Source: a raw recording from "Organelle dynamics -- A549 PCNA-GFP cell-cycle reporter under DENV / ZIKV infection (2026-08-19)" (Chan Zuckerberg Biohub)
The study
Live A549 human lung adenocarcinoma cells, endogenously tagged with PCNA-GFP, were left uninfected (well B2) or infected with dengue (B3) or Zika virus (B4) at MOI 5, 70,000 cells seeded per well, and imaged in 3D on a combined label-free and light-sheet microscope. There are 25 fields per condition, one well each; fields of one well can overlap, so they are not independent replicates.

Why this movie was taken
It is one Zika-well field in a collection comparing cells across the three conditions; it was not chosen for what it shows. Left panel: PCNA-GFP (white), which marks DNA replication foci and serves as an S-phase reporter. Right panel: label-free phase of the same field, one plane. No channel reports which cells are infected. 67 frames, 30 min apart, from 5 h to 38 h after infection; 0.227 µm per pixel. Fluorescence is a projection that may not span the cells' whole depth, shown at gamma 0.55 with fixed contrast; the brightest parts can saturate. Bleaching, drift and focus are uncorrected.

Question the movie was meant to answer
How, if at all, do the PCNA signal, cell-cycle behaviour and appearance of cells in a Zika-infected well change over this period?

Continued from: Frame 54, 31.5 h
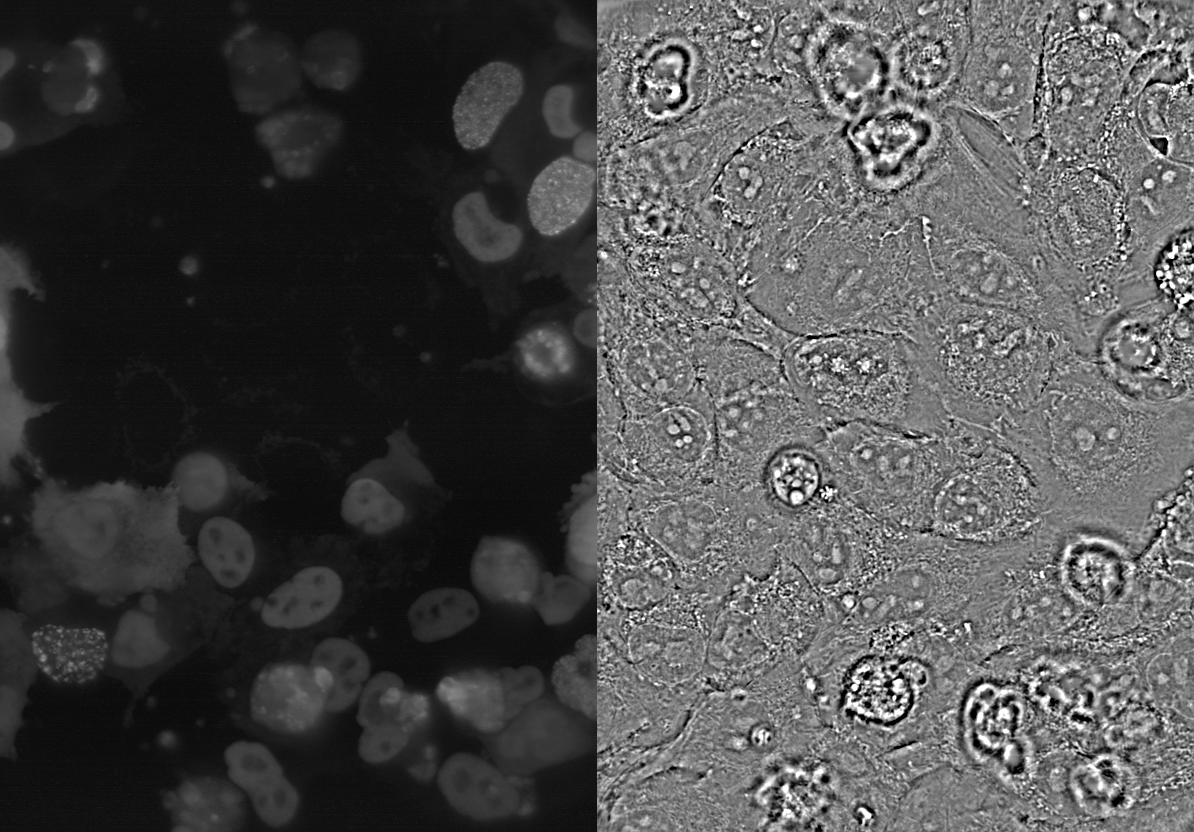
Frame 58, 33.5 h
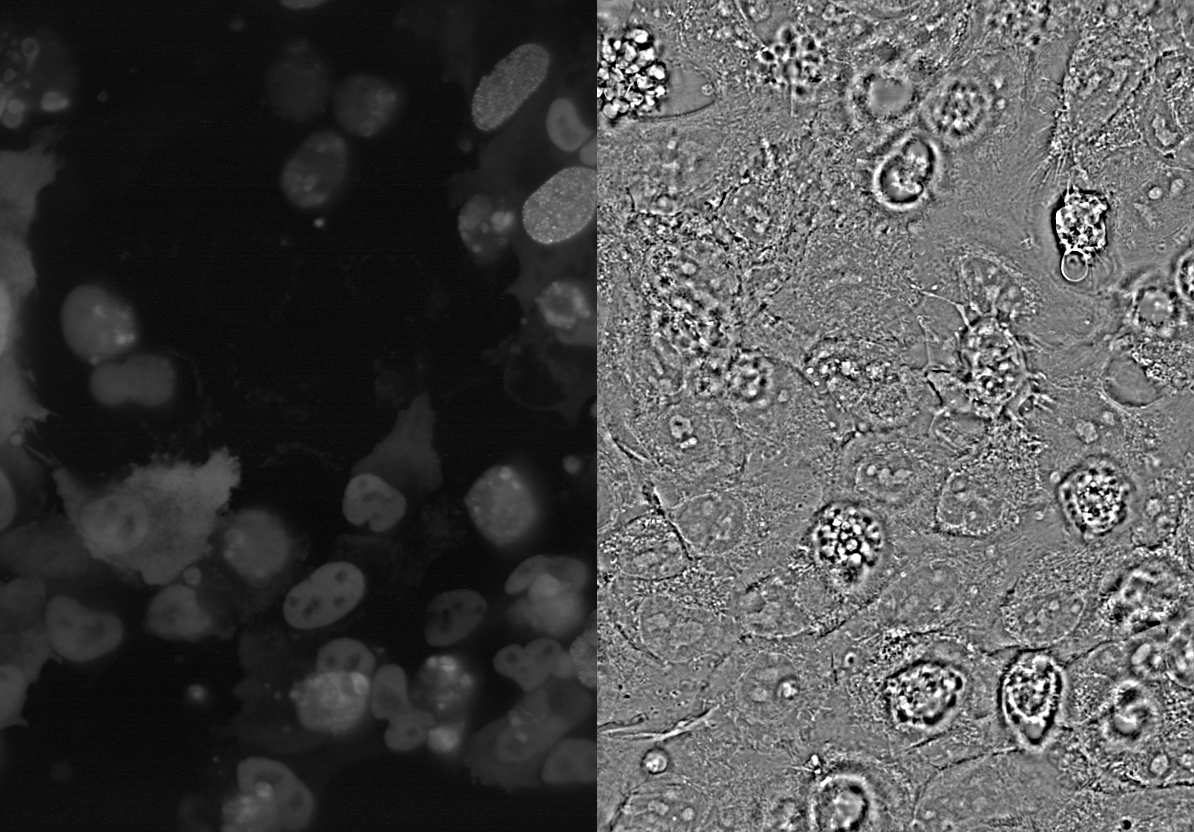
Death keeps taking cells with smooth, non-replicating PCNA, so collapse is not confined to S phase. The kidney-shaped upper-right nucleus crumples by 32 h as its cell retracts on trailing fibres, breaks into patchy PCNA by 32.5 h and ends as a compact, blebbed body. A smooth nucleus beside the cytoplasmic-PCNA cells is intact at 32.5 h, but by 33 h its PCNA is dispersed through a ball of blebs with no daughters. A PCNA-negative cell near the centre abruptly retracts and blebs at 32.5 h and is probably also dying. The dead sphere beside them is displaced by 32.5 h, consistent with lost adhesion.

Replication can still finish: the lower-left nucleus is reduced to fewer, larger foci by 32.5 h and is smooth by 33 h, so it has entered G2. The large upper-right nucleus keeps fine foci after about 17 h, further favouring slowed replication. No new mitosis is clear. Accelerating loss still fits a viral effect without proving it.

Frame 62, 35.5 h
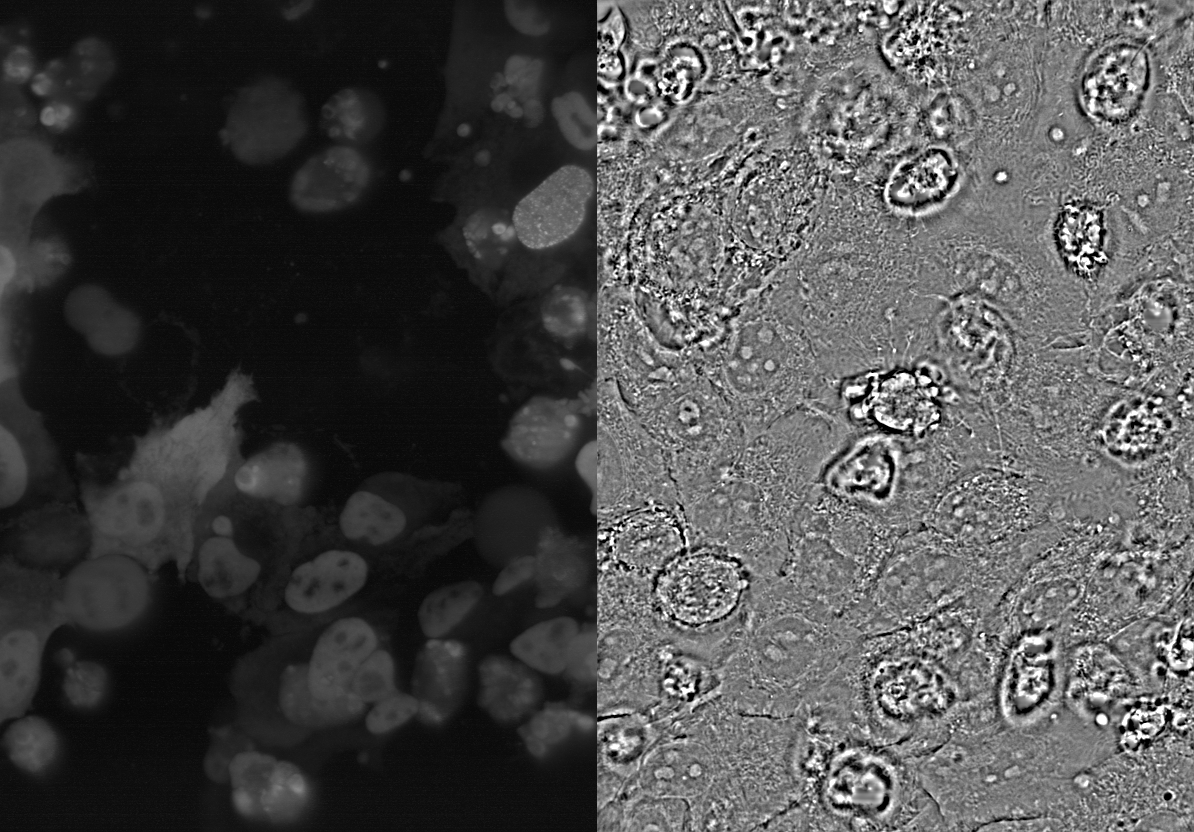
Death strikes mid-replication again, yet one cell probably enters mitosis. The large upper-right nucleus that has held foci since 16.5 h, now elongated, loses them by 34 h. By 34.5 h its PCNA lies scattered in lobes of a violently blebbing cell, which condenses to a refractile oval by 35.5 h without dividing. About 17 h of S phase thus ended in death, like that of its sister, the U-shaped nucleus. The speckled nucleus below it, which came into view from the right edge, is a different cell; its foci fade briefly at 35 h but return, so one nucleus is still replicating.

The lower-left cell, probably the one that entered G2 by 33 h, swells and rounds from 35 h. At 35.5 h PCNA fills its smooth, unblebbed disc, favouring nuclear envelope breakdown after a G2 of about 2 h, though no chromosome plate is visible.

A central PCNA-negative cell blebs abruptly at 35.5 h. By 35 h a spread lower-right cell with a smooth nucleus, probably a daughter of the 28 h division, has blebbed too. The dead body over an intact lower nucleus dims sharply by 35 h, perhaps because its membrane ruptured and soluble PCNA escaped. Any viral role remains unassigned.

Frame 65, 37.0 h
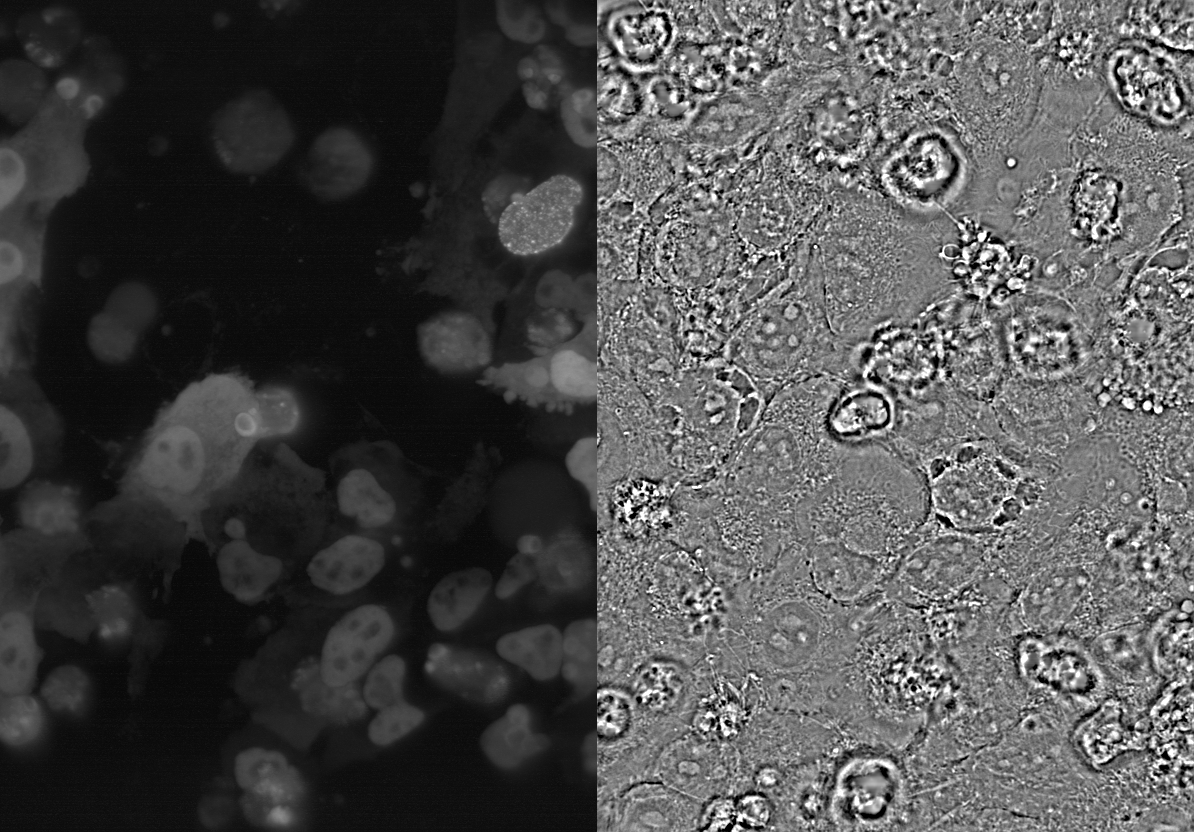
Vacuolation now appears more clearly beside cell death. The central cell with a notched, smooth-PCNA nucleus develops large, clear compartments around its margin by 36.5 h, which enlarge by 37 h, and a PCNA-negative cell to its left shows similar ones. In other cells Zika causes ER-derived vacuoles [PMC6971992], but gaps opening along a retracting edge could look alike.

The remaining upper-right S-phase nucleus, in view for about 11 h, now carries coarser, brighter foci than at 35 h. It is probably still advancing through S, although replication stress remains possible.

The lower-left cell I judged mitotic probably divides. Its smooth disc becomes two apposed bodies with a line between them by 36 h, and these flatten without blebbing by 36.5 h. Their PCNA stays dim and spread, so nuclear re-import is not yet visible. The neighbour to the left, already drawn in at 35.5 h, is a blebbed, PCNA-filled body by 36.5 h.

A PCNA-negative cell blebs by 36 h and stays contracted; another rounds on retraction fibres, then becomes untraceable among neighbouring bodies, leaving mitosis or death open.

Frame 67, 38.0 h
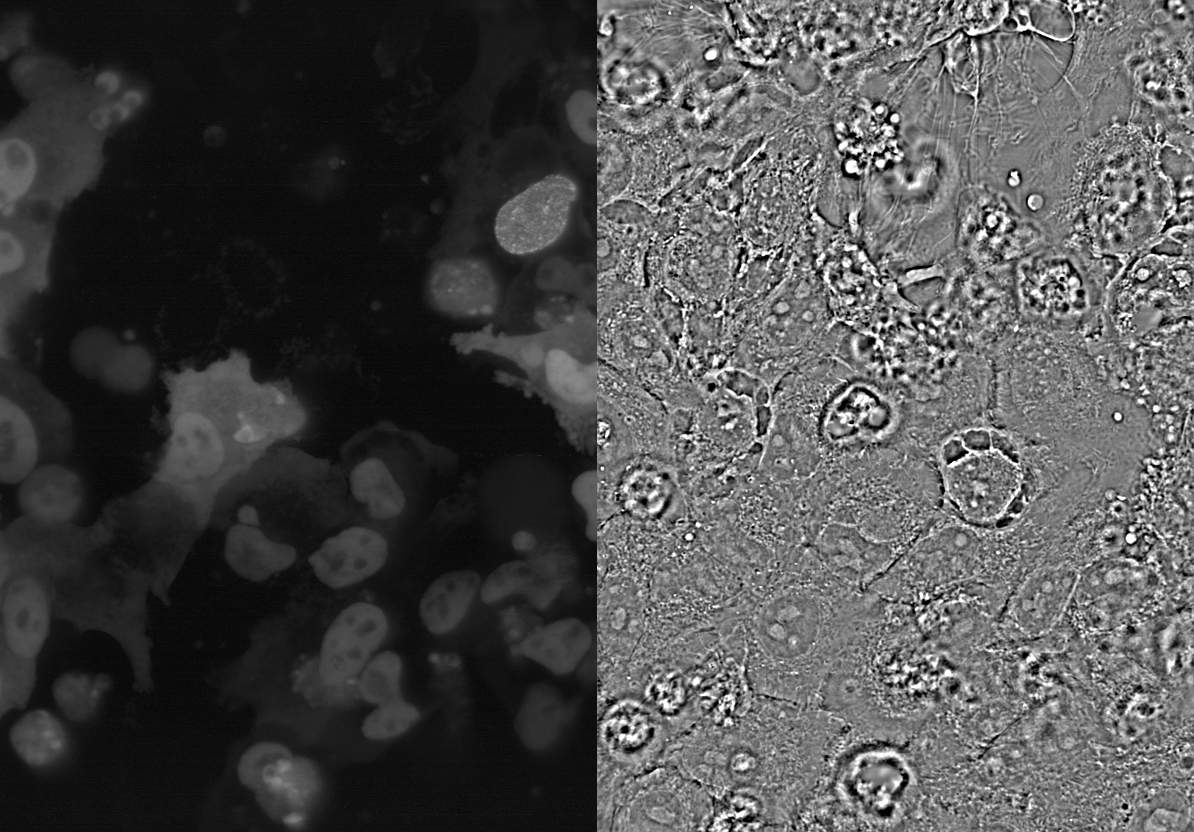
The monolayer is now coming apart as dying cells lose adhesion. Between 37.5 and 38 h, a PCNA-negative cell at the top retracts toward its attachments, leaving long fibres over newly bare substrate. Two dim, PCNA-filled dead bodies nearby become one by 37.5 h and are nearly gone by 38 h, while a refractile body beside the gap goes out of focus, so dead cells are probably lifting off. A lower-right dead body also loses its diffuse PCNA, leaving a small fragment, which suggests rupture or detachment.

The notched-nucleus cell contracts as its clear compartments become fewer and larger, yet PCNA stays nuclear; vacuoles and retraction gaps remain possible. The motile cell with cytoplasmic PCNA spreads over or under a dead body; engulfment is unproven.

The last S-phase nucleus, which came into view from the right edge, has held foci for at least 12 h and they are now finer again, so my coarsening-based case for advancing replication weakens. Overall, death overtook persistent cycling, but without infection markers or the uninfected comparison, Zika's contribution remains unproven.

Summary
PCNA clamps polymerases to DNA, so nuclear foci mark replication, while smooth PCNA marks G1 or G2. It spreads through the cell when the nuclear envelope breaks down and returns to rebuilt daughter nuclei. These A549 cells began unsynchronised, with about eight nuclei carrying foci at 5 h. Many finished S phase from 5.5 to 14 h, passed through a G2 of roughly two hours and divided quickly. A new group entered S phase from 12.5 to 16.5 h. After 16.5 h PCNA-positive divisions became rare but did not stop: one cell probably divided at 27.5–28 h and another at 35.5–36 h. PCNA-negative cells divided until about 29.5 h.

One cell was probably dying by 16.5 h and collapsed by 19 h. From about 20 h, blebbing, rounding and fragmentation became increasingly common, striking cells with foci, cells with smooth PCNA and cells without visible PCNA. By 38 h one nucleus in view clearly held foci, vacuole-like compartments had appeared, and dead cells were probably detaching, leaving substrate bare.

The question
The movie answers this partly. It shows the changes in this field clearly: orderly S phase and division early (5–16.5 h; 5 and 12 h frames), replication coexisting with the first deaths (21.5 h), then widespread death with few replicating nuclei (31.5 and 38 h). No uniform cell-cycle arrest is evident, since nuclei still finished S phase at 24.5 and 33 h and both cells then probably divided.

Comparison fields help with the deaths. Refractile, rounded or blebbing material rose from under 1% to about 12% of this field, reached about 8% in a second Zika field and about 9% (19% at its peak) in a dengue field, but stayed near or below 1% in two uninfected fields imaged the same way. Phototoxicity alone is therefore an unlikely cause, and the death is associated with the infected wells. Nuclei with foci also became fewer in the uninfected fields, so the late fall in S phase need not be viral; crowding, death of S-phase cells, movement out of view or bleaching could add to it. Infected cells are unmarked and each condition is one well, so no single event can be assigned to Zika.

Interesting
1. Two sister nuclei, born at 8 h, entered S phase at 15.5 and 16.5 h and never finished: one kept foci for about 12 h and the other for about 17 h before their cells blebbed and died. A different nucleus at the right edge held foci for at least 12 h, to the end, whereas one followed early in the movie showed clear foci for only about 5 h. These cells could have slowed replication, replication stress or over-replication. I am confident of the persistence, but not the cause. EdU pulses, γH2AX and DNA-content staining, with a viral antigen stain, would separate these.

2. One mitosis, at 9–10 h, left two nuclei side by side and a separate sheet of cytoplasm with no visible nucleus. This sheet held diffuse PCNA, stayed spread for about 11 h, blebbed at 21 h, re-extended as a spindle and contracted by 25 h. It was probably an anucleate fragment made by a misplaced furrow, which would mean that this blebbing and contraction needs no nucleus. My confidence is fairly high, since neither channel shows a nucleus. DNA and membrane markers would confirm it. Other cells with cytoplasmic PCNA did have nuclei and extended ruffles, and leakage, poor import or higher expression could explain them.

3. The top cell's paired nuclei gained foci together at 14.5 h and vanished into one blebbing body by 22.5 h; another smooth pair collapsed similarly by 28.5 h. These were probably binucleate cells, perhaps after failed cytokinesis. My confidence is moderate, because boundaries were unclear. A membrane marker would confirm it, and tracking with matched controls would show whether such cells die more often.

